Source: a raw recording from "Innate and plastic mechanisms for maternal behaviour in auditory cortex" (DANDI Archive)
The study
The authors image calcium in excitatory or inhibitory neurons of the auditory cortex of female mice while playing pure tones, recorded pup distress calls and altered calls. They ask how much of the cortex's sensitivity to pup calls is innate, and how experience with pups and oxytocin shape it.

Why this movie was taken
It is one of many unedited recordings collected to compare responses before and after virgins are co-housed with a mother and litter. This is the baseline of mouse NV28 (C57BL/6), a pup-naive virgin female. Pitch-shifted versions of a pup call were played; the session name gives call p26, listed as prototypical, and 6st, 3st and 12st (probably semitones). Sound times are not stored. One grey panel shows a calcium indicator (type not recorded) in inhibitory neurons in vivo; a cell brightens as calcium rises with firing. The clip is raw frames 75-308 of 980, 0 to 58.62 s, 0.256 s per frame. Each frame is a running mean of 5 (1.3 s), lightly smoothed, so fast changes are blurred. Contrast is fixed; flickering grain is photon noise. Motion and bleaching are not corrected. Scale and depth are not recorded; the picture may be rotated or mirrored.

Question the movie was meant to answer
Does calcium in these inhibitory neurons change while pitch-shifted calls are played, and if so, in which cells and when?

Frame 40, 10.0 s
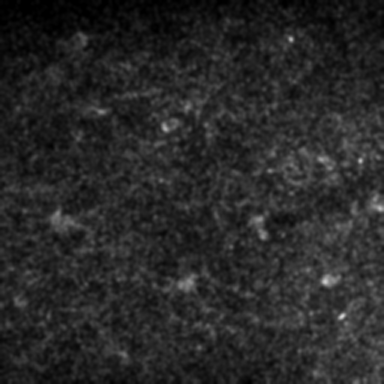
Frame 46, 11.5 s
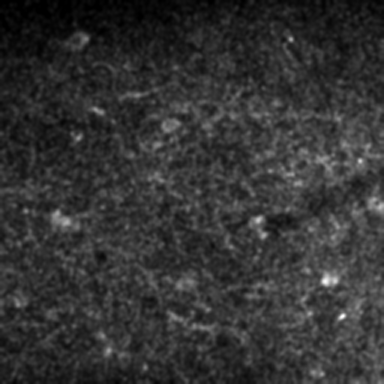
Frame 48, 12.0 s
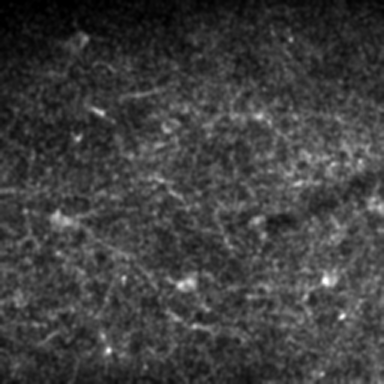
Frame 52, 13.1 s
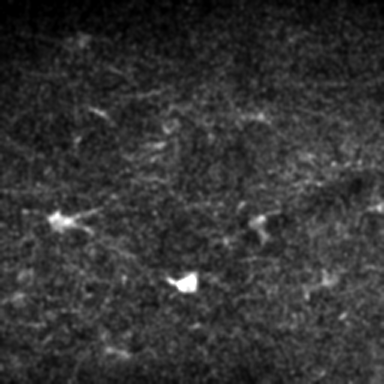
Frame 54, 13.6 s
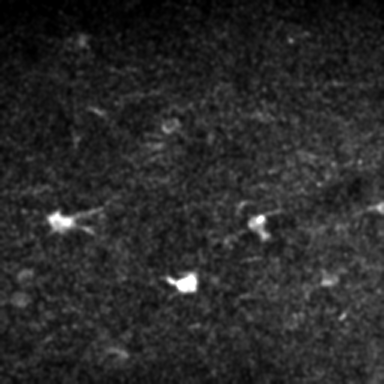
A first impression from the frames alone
The two on-beat neuropil surges look like real calcium, because the same neurites are in focus earlier without a surge. Seen: near 12 s and 43 s the neuropil about doubles across the field. Some landmarks of those moments were already visible while the neuropil was dim: at 8.2 s the neurite below the lower soma and the slanting dendrite between the multipolar and lower cells, and at 38.4 s the mid-field arc and the curved process near the ring-shaped cell. Those earlier moments act as partial plane-matched controls, which the notes used only for the second event. Inference: a new slice alone does not explain the gain, so shared calcium in interneuron dendrites and axons is likely. Both events fall on the 10.2 s beat reported from other recordings, so a sound is a plausible cause in this pup-naive female. The landmark match is incomplete.

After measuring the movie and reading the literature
Every third trial lights up interneuron neuropil
In the hearing cortex of three mice that had never met pups, the fine branches of inhibitory neurons brightened together most strongly at every third tick of a 10.24-second clock, possibly because three pitch versions of a pup call take turns, though the sound times needed to prove this are not stored.

What cannot be tested comes first: sound times, stimulus order, a silent control, a calcium-independent channel and behaviour are all missing. The cause of the surges is therefore inferred.

The question was whether two field-wide brightenings of fine processes, at 12 s and 43 s, are calcium or a new slice of tissue coming into focus. The field median about doubles both times, in all quadrants. The first reader's control holds when measured. A neurite below the lower cell is equally sharp at 8 s and 12 s, yet the tissue beside it doubles (161 to 326). Four structures sharp at 38 s gain 1.6-2.1-fold with their surroundings at 43 s; the sixth, a slanting dendrite, is a weaker match. Quiet frames resembling the 43 s image stay dim, and the most displaced seconds show no surge. Over 22 trials in four movies, surge size does not follow change in image pattern. Focus shifts do alter which neurites and somata appear.

The beat is right but incomplete. In raw frame numbers, surges start at multiples of 40 frames, 10.24 s, in 5 of 6 movies; the sixth shows none. The movie's running mean did not make them: with it undone, they begin 2-3 frames after the tick and last about five frames before decaying. A third surge here, at 16.9 s, is off the beat and was missed.

Only two beats of this clip carry a large surge, and a pattern across recordings may explain it. In 4 of 4 pitch-shift movies from three mice, the two largest responses are the two slots divisible by three, 8 of 8 (exact p 0.0001; 0.002 with one movie per mouse). Tempo movies do not follow this rule. The pattern was noticed in the same excerpts, each showing five or six measurable trials of about 24. The session name lists three pitch shifts, so the simplest reading is three versions in rotation, one driving the neurites most. I first saw a graded order among all three; the test does not support it (p 0.20, and this movie is reversed), so that claim is dropped.

The route is open too. Sounds elicit small, sound-specific movements and arousal. Reliable, coherent sensory neuropil is known from visual cortex (PMC5519560), so the surge itself is ordinary. What I did not find in print is the every-third-trial rule in inhibitory-labelled auditory neuropil of pup-naive females. The source paper could not be opened. Full recordings with stimulus order would settle it.

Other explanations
1. Axial motion alone. For: neurites and somata in view do change at surges in 813 and 881; no structural channel. Against: checks as above; largest lateral trial shift (1.4 px, 807 slot 680) had almost no surge. 5% as sole cause; probable as contributor to which neurites show.
2. Instrument. Added light: excluded in 807 and 881, where vessels gain 2-26 units and surround 73-161. The vessel ROI in 813 itself rose about as much in proportion (106 to 253 against 225 to 545), so that movie gives no vessel support. Multiplicative gain: vessels do not exclude it (881 ratios 1.2-5.5x on tiny values), but unchanged contrast of the lower neurite beside a doubled flank, and somata at 1.24-1.47x against neuropil at 2.1-2.5x in class-0 slots of 881, do. In 998 somata rose more than neuropil (1.38 against 1.25), which does not help. 2%.
3. Sound-evoked twitch or arousal. Small sounds-specific movements are published; the off-beat 16.9 s surge shows an unclocked source. Untestable here. About 30%.
4. Chance every-third pattern, found after looking: about 1-2%.
5. Expression leaking into excitatory cells: indicator and promoter unrecorded, cannot be excluded.

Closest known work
Nearest, opened in passages: PMC5519560. Mouse V1 neuropil responds to gratings more reliably than cells and coherently over 200 um. Same: stimulus-locked, field-wide neuropil calcium. Different: vision, general labelling, interneurons excluded. Left as new: inhibitory-labelled auditory neuropil in pup-naive virgins with an every-third-trial size rule.
PMC7318612 (opened): z-motion alters apparent signals of VIP interneuron boutons; the artefact at issue, with a vessel marker absent here.
PMC9905016 (opened): sound-specific movements predict sound responses in V1; supports rival 3.
PMC13326863 (opened): tones elicit whisker twitches; auditory cortex cells analysed after neuropil subtraction.
PMC7331716 and PMC11538960, opened: auditory two-photon studies; in the passages seen, neuropil is subtracted.
PMC8387235 (opened): auditory photometry to pup calls rises in co-housed virgins; bulk signal; no pitch series in the passages seen.
PMC5830453 (opened): only a reference matched.

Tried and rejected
Graded order of three classes: rejected as unproven. Nearest-neighbour prediction of neuropil from image pattern: it predicted 310 for frame 48 and 275 for frame 168, actual 306 and 317, which taken at face value favours focus; but the neighbours were the other surge's frames, which share the calcium pattern, so only quiet matches were used. Gain regression: slopes below 1 for quiet pairs, so not used. Darkest-3% mask: rose up to 3.4x, as it contains weakly labelled tissue. Periods 2, 4 and 5 gave no separation; 6 repeats the 3-slot rule; period 7 had one class at 0.62 on few slots.

